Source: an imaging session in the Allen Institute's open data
# A group of motor cortex cells switches on at the first lick, while the neuron that earns the water keeps its own time

In this session one neuron in a mouse's motor cortex was wired to a water spout. Its activity drew the spout to the mouth on 95 of 103 trials, and the cells around it seemed to ramp up together over the last second before each reward. It looks like a circuit that has learned to work towards a goal.

The cells were doing something simpler. The neighbours stayed flat while the spout approached, then switched on within a fifth of a second as the mouse began to lick. Much the same group had been switching on together before the task started. The wired neuron, meanwhile, barely followed the trials: the activity it showed before the task would have brought the spout in about 94 times.

## The circuit and the task

Layer 2/3 of primary motor cortex combines input from sensory cortex, frontal cortex and thalamus, and passes it to the deeper cells that command movement. A brain-computer interface tests how freely the animal can steer one cell in this network, the conditioned neuron. In published work with this task, mice raised that neuron's activity within tens of trials, most other cells changed little, and most of the spout's travel came in the last second before reward (Daie and colleagues, 2026, bioRxiv preprint).

Here 22 hand-picked cells, 150 micrometres deep, were imaged 58 times a second in a five-month-old male mouse. They were watched for about 100 seconds with no task, then for 19 minutes of trials. Water restriction had begun three days earlier, so training was probably at an early stage. The mouse carried a Cas9 gene, but the records name no gene edit, calcium indicator or cell type.

Each trial began with a tone and the spout 7 mm from its final position. The spout advanced at a speed set by how far the conditioned neuron's fluorescence exceeded a threshold. If it arrived within 10 seconds, a lick released water, as happened on 93 trials. After a success the spout stayed for three seconds, then withdrew once the neuron fell briefly quiet. The activity needed for a full journey was raised three times, ending at 2.1 times the initial demand. The spout's control signal followed this neuron, and no other, with a delay of about 40 milliseconds. Activity below is given as a percentage of each cell's baseline, its brightness in its quieter moments.

## The neighbours step up as the tongue comes out

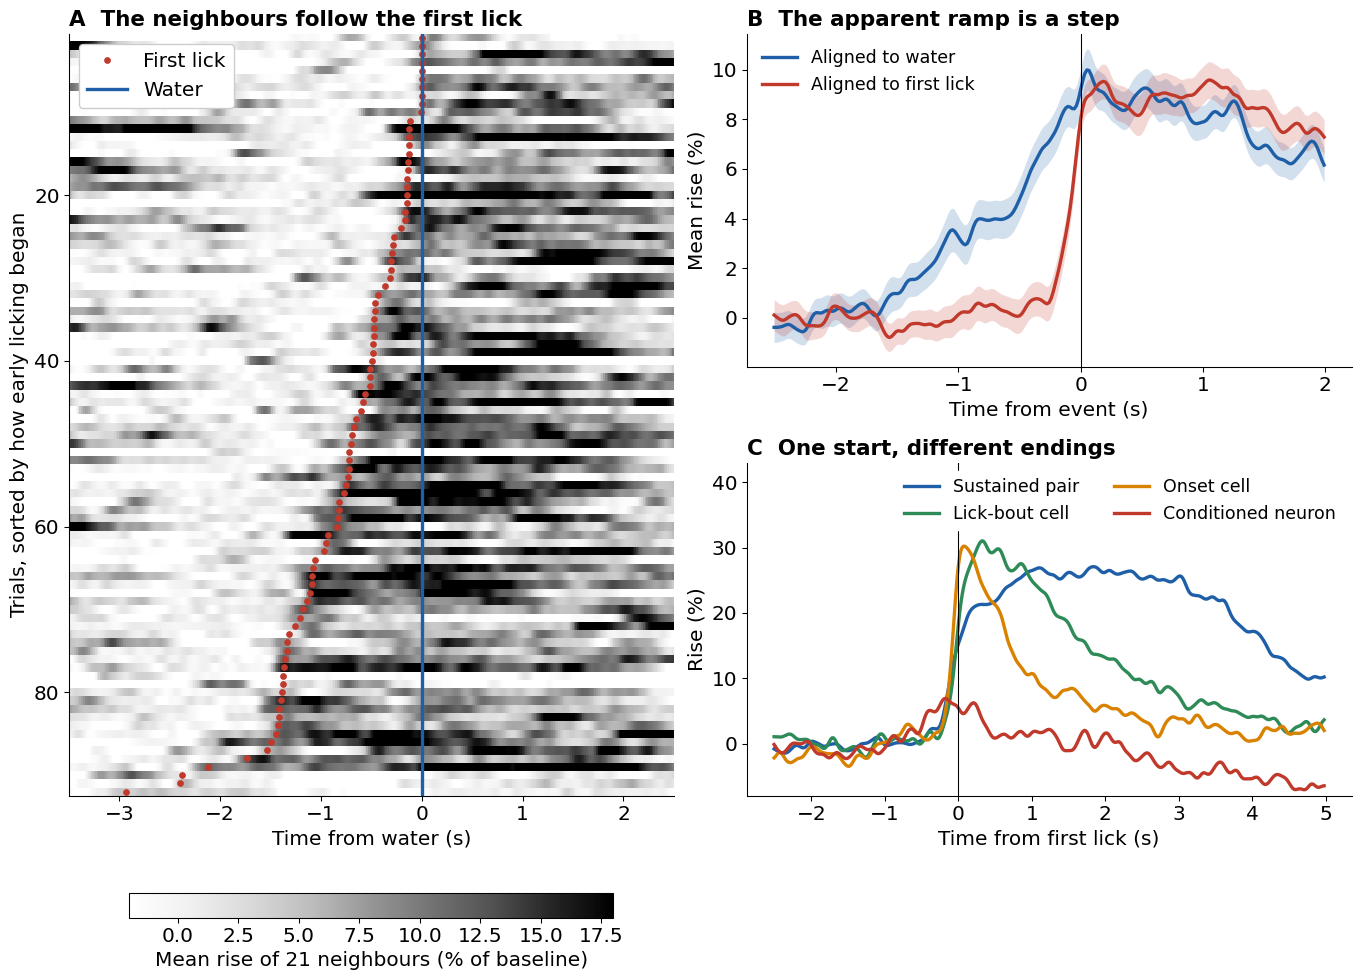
The mouse did not wait for the spout to stop. On 82 of the 92 rewarded trials after the first, it began licking early, typically with 1 mm still to go. The first lick led the water by a median of 0.63 seconds, and this lead varied enough to show which event the cells followed.

They followed the lick (panel A). Averaged around the water, the 21 neighbours took 1.06 seconds to climb from a fifth to four-fifths of their peak. Averaged around the first lick, they took 0.17 seconds (panel B). The ramp is a sharp step that falls at a different moment on each trial. In the half second after the first lick, 16 of the 22 cells brightened more than chance allows, seven of them by 13 to 28%.

Very little foreshadowed the step. The neighbours sat 6 to 8% above baseline whether the spout was 6 mm away or under 1 mm, and jumped to 16% with licking. No cell had risen reliably 0.4 to 0.9 seconds before the tongue touched the spout. Eleven had risen in the last quarter second, and the group's climb began about 0.18 seconds before contact. Because the jaw and tongue must move before contact, this activity could accompany the movement without leading it. The start of a trial drew only a flicker: six neighbours rose by 2 to 6% within a quarter second of the tone, which sounded just as the spout turned round.

Water added little. The step was 9.5% when the spout stayed dry for at least the first half second, and 7.9% when water came almost at once. On held-out trials, lick times predicted 7.8% of the average cell's variance and 33% of the best cell's. Adding the time of water left that average unchanged.

Licking also shifts the brain by a few micrometres, which can fake a response. But eight cells remained 7 to 27% brighter during licking in seconds with no detectable sideways shift. Four cells changed by less than 1.5% at the first lick, which argues against a uniform glow from surrounding tissue, although such glow could explain the smallest responses.

The likely cause is a shared input that arrives when the animal starts to act. Movement signals are known to be widespread in the mouse brain and strong in motor regions (Wang and colleagues, 2025, Nature Neuroscience). The action here need not be the tongue's alone, since only contact with the spout was measured. On one of three misses with no contact, the neighbours rose by about 20% around the time-out; on the other two they stayed within their usual fluctuations. The mouse may have licked the air, shifted its body or become more alert.

## Two cells hold the state after others let go

The cells started together but ended at different times (panel C above). An onset cell peaked within 0.1 seconds of contact and had lost half its response by 0.7 seconds. A lick-bout cell, the one that tracked lick rate best, peaked at 0.3 seconds and had halved by 1.7 seconds. Two sustained cells rose to plateaus of 34% and 20%, and did not fall to half until about 4.3 seconds. They outlasted the licking itself, which typically ended after 3.3 seconds.

The sustained pair stood apart in other ways. They rose on 96% and 90% of bouts. Their brightness swelled and sank continuously, without the isolated sharp peaks of most neighbours. They were also the most tightly coupled pair in the field, with a correlation of 0.74 against 0.22 for the typical pair and 0.55 for the runner-up. Their frame-to-frame noise was independent, so they were not one patch of image counted twice, though they could be two parts of one cell.

Smooth signals like these are expected from cells that fire fast and steadily. Some classes of inhibitory interneuron do so in layer 2/3 of sensory cortex (Sachidhanandam and colleagues, 2016, Cell Reports). My guess is that these two are interneurons that pool local excitation or receive a common arousal signal. Their inhibition could help cut short the onset cell's response. Nothing here identifies them, and slower calcium clearance could account for part of their persistence.

## The group was active before the task

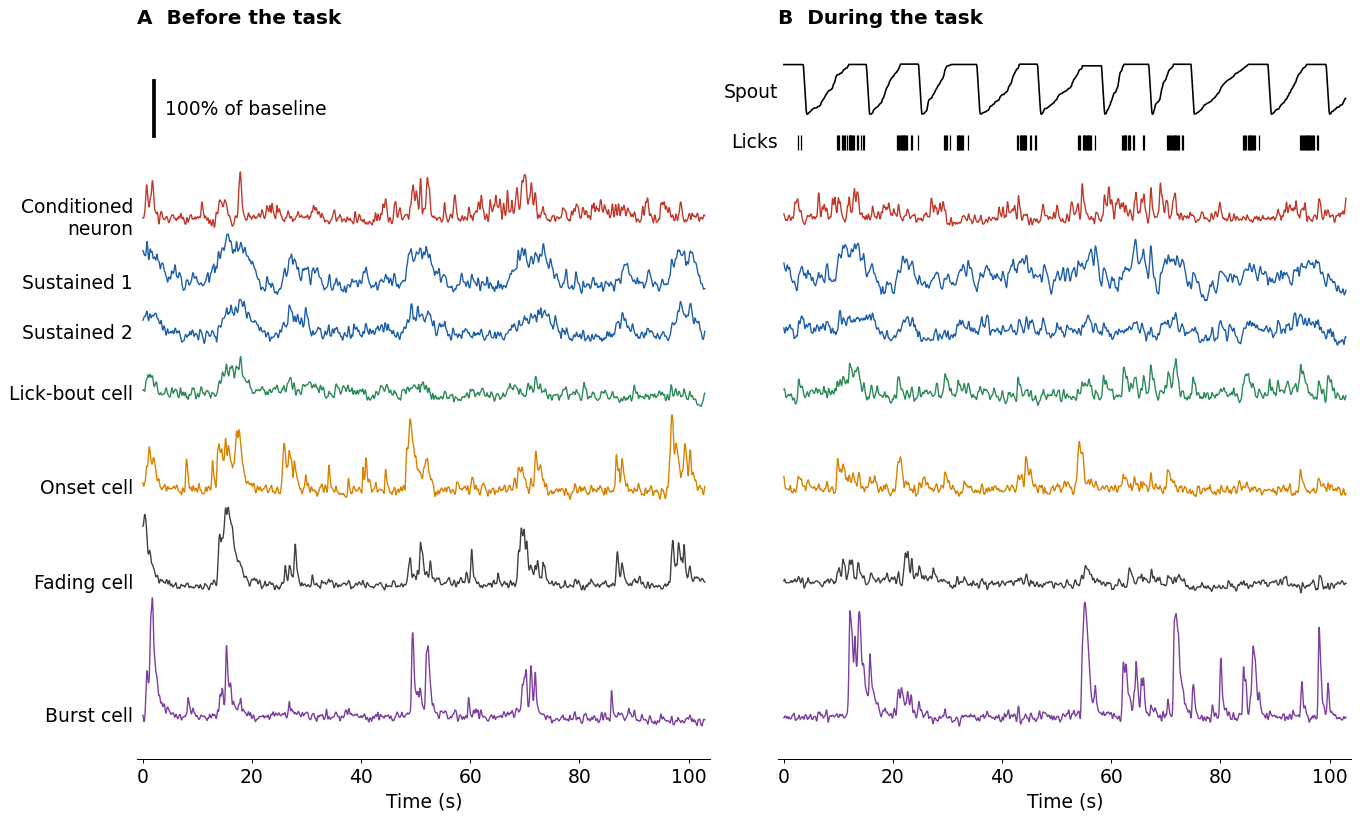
With no trials running, the sustained pair swelled seven times in about 100 seconds. These episodes lasted 1 to 7 seconds and filled a third of the time (panel A). The pair was even more tightly coupled then, at 0.86, and it did not rise alone. Among the other 20 cells, those recruited most in these spontaneous episodes tended to be those recruited most by licking later, with a rank correlation of 0.71.

The pattern of coupling across all pairs also carried over into the task, with a correlation of 0.60, higher than in any of 2,000 shuffles of cell identity. The brain hardly moved sideways before the task, which is further evidence that the shared activity is neural.

The match was incomplete. The onset cell rose 38% in spontaneous episodes but only 14% over the first two seconds of a lick bout. The lick-bout cell did the reverse, at 12% and 23%. Behaviour was not logged before the task, so the episodes may have been fidgeting, grooming, surges of arousal or licking itself. The simplest reading is that this patch has a ready-made active state, set by its wiring, shared inputs and any earlier training, and that different actions weight its members differently. In the task that state returned with each lick bout, about every 11 seconds (panel B).

## The conditioned neuron did not time its activity to the trials

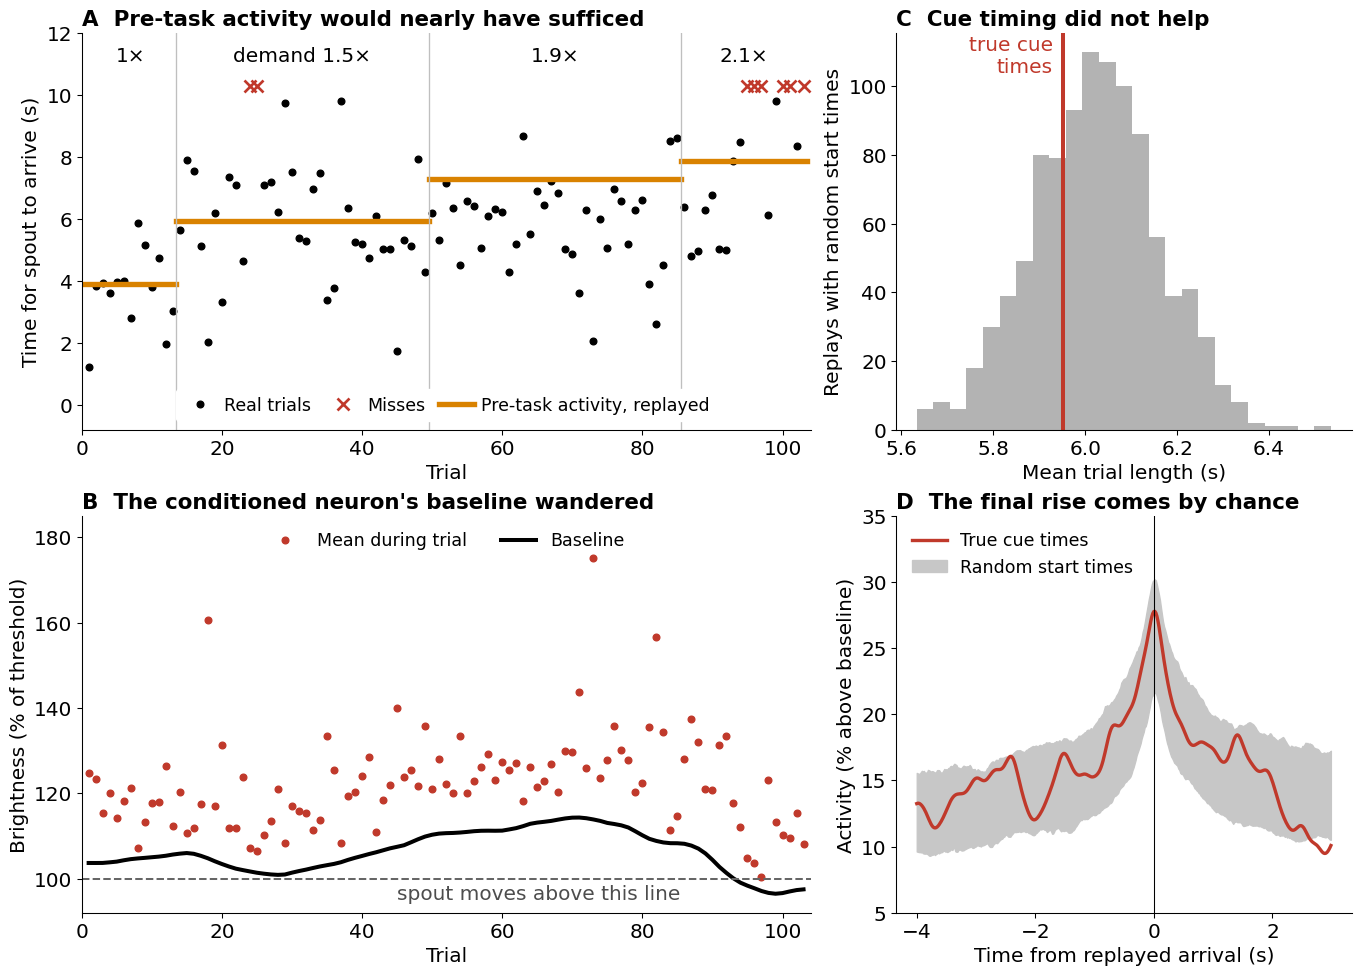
The conditioned neuron was an active cell with frequent brief peaks. It averaged 13% above baseline while it controlled the spout, 14% between trials and 13% before the task.

Its recorded activity can be replayed through the spout's rule, which reproduces the real outcome on 101 of 103 trials. Replayed from random starting moments near each true tone, the neuron succeeded just as often: 95 times, with a chance range of 91 to 99. Those trials lasted 6.02 seconds on average, against 5.95 from the true tones (panel C). Even its activity from before the task gave 94 successes, although more slowly at the higher demands: 7.2 seconds in trials 50 to 85, against the real 5.8 (panel A).

The neuron did peak as the spout arrived, but the rule itself produces that peak. A journey driven by activity is most likely to end while activity is high. In the final second the neuron stood 20% above baseline, and random starts gave 19% (panel D). Its small rise just before the first lick, about 7%, was likewise what chance predicts for a cell that is pushing the spout into reach. The last second covered only 21% of the journey, close to the 18% of a steady glide, and unlike the late rush in the published task.

One stretch points towards learning. From trial 69 to trial 94 the neuron averaged 19% above baseline, up from 13.5% earlier, the largest increase of any cell. However, it also rose between trials, from 12% to 17%, it gained nothing from the tone's timing, and it fell back at the end. I picked that stretch after seeing it, and the trend over the whole session was not significant. A passing rise in excitability or background input is possible. Control on cue did not appear.

## Baseline brightness and noise supplied half the drive

The threshold sat about 5% below the neuron's baseline before the task. The spout therefore crept forward even when the cell showed no peaks. Baseline brightness and imaging noise together supplied an estimated 44 to 51% of the drive, or more if baseline is defined more loosely. The peaks still mattered: without them only about a third of trials would have succeeded.

Slow changes in baseline also mattered a great deal (panel B above). The baseline was 7% higher in trials 50 to 85 than earlier, which explains most of the speed gained over pre-task activity. More steady firing could raise it, and would be a way of learning the task without timing. But a change in focus could raise it too, and four other cells brightened as much. In the last nine trials the baseline lay 13% below that level, and under the threshold. Six of the session's eight misses fell there. With the mid-session baseline restored, the same peaks would have completed all nine trials.

The cause of the final dimming is uncertain. The image had slipped by about 4 micrometres, and other cells changed by anything from a 23% loss to a 12% gain, which suggests optical drift. But the slip came nearly two minutes before the misses began, and every trial in between succeeded, so the neuron may instead have lost some steady firing. For most of the session, though, its ordinary activity was enough to earn water, and extra activity only shortened the wait. My guess is that this circuit had little reason to change.

## One cell bursts on fewer than half the bouts

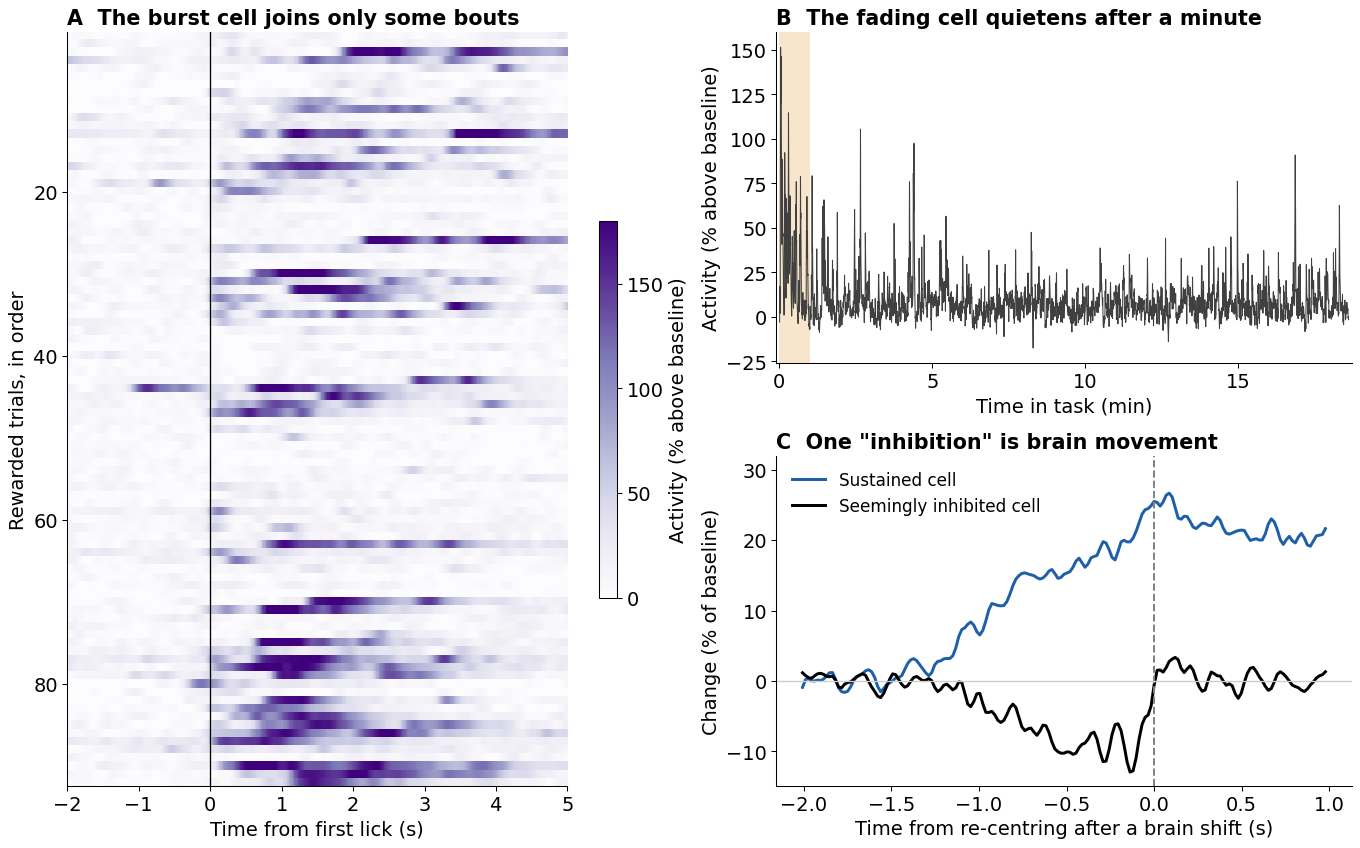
The largest responses to licking came from a cell that often gave almost none (panel A). This burst cell rose more than 80% on 42 of 92 rewarded bouts, with a median peak of 168%. On the other 50 its median peak was 28%. Bursts typically passed 80% about 0.6 seconds after the first lick. Seventeen did so before the water, and the cell burst just as strongly before the task, so reward is not required.

The number of licks did not explain the difference: 12 on bouts with a burst and 13 on those without. Brain movement did differ, with a jolt on 71% of burst bouts and 40% of the rest. Bursts also came in runs of trials, but that clustering largely vanished when displaced moments were left out. Displacement alters this cell's brightness, so both patterns may be partly optical. The bursts themselves are real, since 34 remained.

The sustained pair hardly distinguished the two kinds of bout. The conditioned neuron did, averaging 24% with a burst and 11% without, mostly after the spout had arrived and its activity could earn nothing. The two cells were also correlated before the task, at 0.58, though only at 0.18 in the stillest seconds of the task. My guess is that the burst cell reports a second action that sometimes accompanies drinking, perhaps a forelimb or postural movement. If so, that action may be a handle on the conditioned neuron that the mouse had not yet learned to use.

## One cell fades after the first minute

Another cell was among the liveliest at the start and then nearly dropped out (panel B). This fading cell spent 21% of the first minute more than 50% above baseline, and 0.9% of the remaining time. Its response to a lick bout fell from 34% in the first ten trials to 7% after trial 30, and most of that remainder came with brain movement. The onset cell declined too, from 35% to 13%, but gradually, and was weakest in the last quarter of the session.

The fading cell's baseline did not dim, and the mouse did not lick less in each bout. The stronger sustained cell did not weaken, giving 26% early and 33% later. The decline was therefore selective.

Pyramidal cells in motor cortex are known to respond to a new reward and then habituate over days of training (Lee and colleagues, 2022, eLife). That fits poorly, because this cell faded within minutes and was also strongly active in the spontaneous episodes before the task. It may instead follow restless movement or alertness that subsided as the mouse settled into drinking.

## A third of the cells largely ignore the task

For eight cells, neither tone, spout arrival, water nor licking predicted more than about 1% of the variance on held-out trials. They were not silent. Seven of them produced occasional peaks, the largest reaching about 90 to 210%, and each had between 4 and 33 clear events in the session. One was the conditioned neuron's closest partner during the task, with a correlation of 0.48, which held at 0.45 when the brain was still. The conditioned neuron thus shared more with a cell nearly indifferent to the task than with the cells that marked every drink. Such cells presumably follow inputs or movements that the task never measured.

Clear inhibition was scarce. Two cells dimmed at the first lick, and the stronger dip, 6.5%, proved false. The microscope re-centred its cell outlines about once a second, and this cell's brightness snapped back by 11% at that instant, while a sustained cell carried on undisturbed (panel C). Licking had pushed the cell partly out of its outline. The other cell's dip, about 3%, persisted when the brain was still and may be real suppression.

## What this session says about the circuit

These are 22 chosen cells in one mouse, so the fractions do not describe the layer as a whole. Within them, the dominant event was a fast switch from waiting to acting. It recruited a group that was already active before the day's trials, with a steady core of two cells and other members that were brief, occasional or fading. The conditioned neuron sat at the edge of that group. Whether a stricter threshold would have drawn it in, or moved its activity to the time when it counted, is a question this session leaves open.

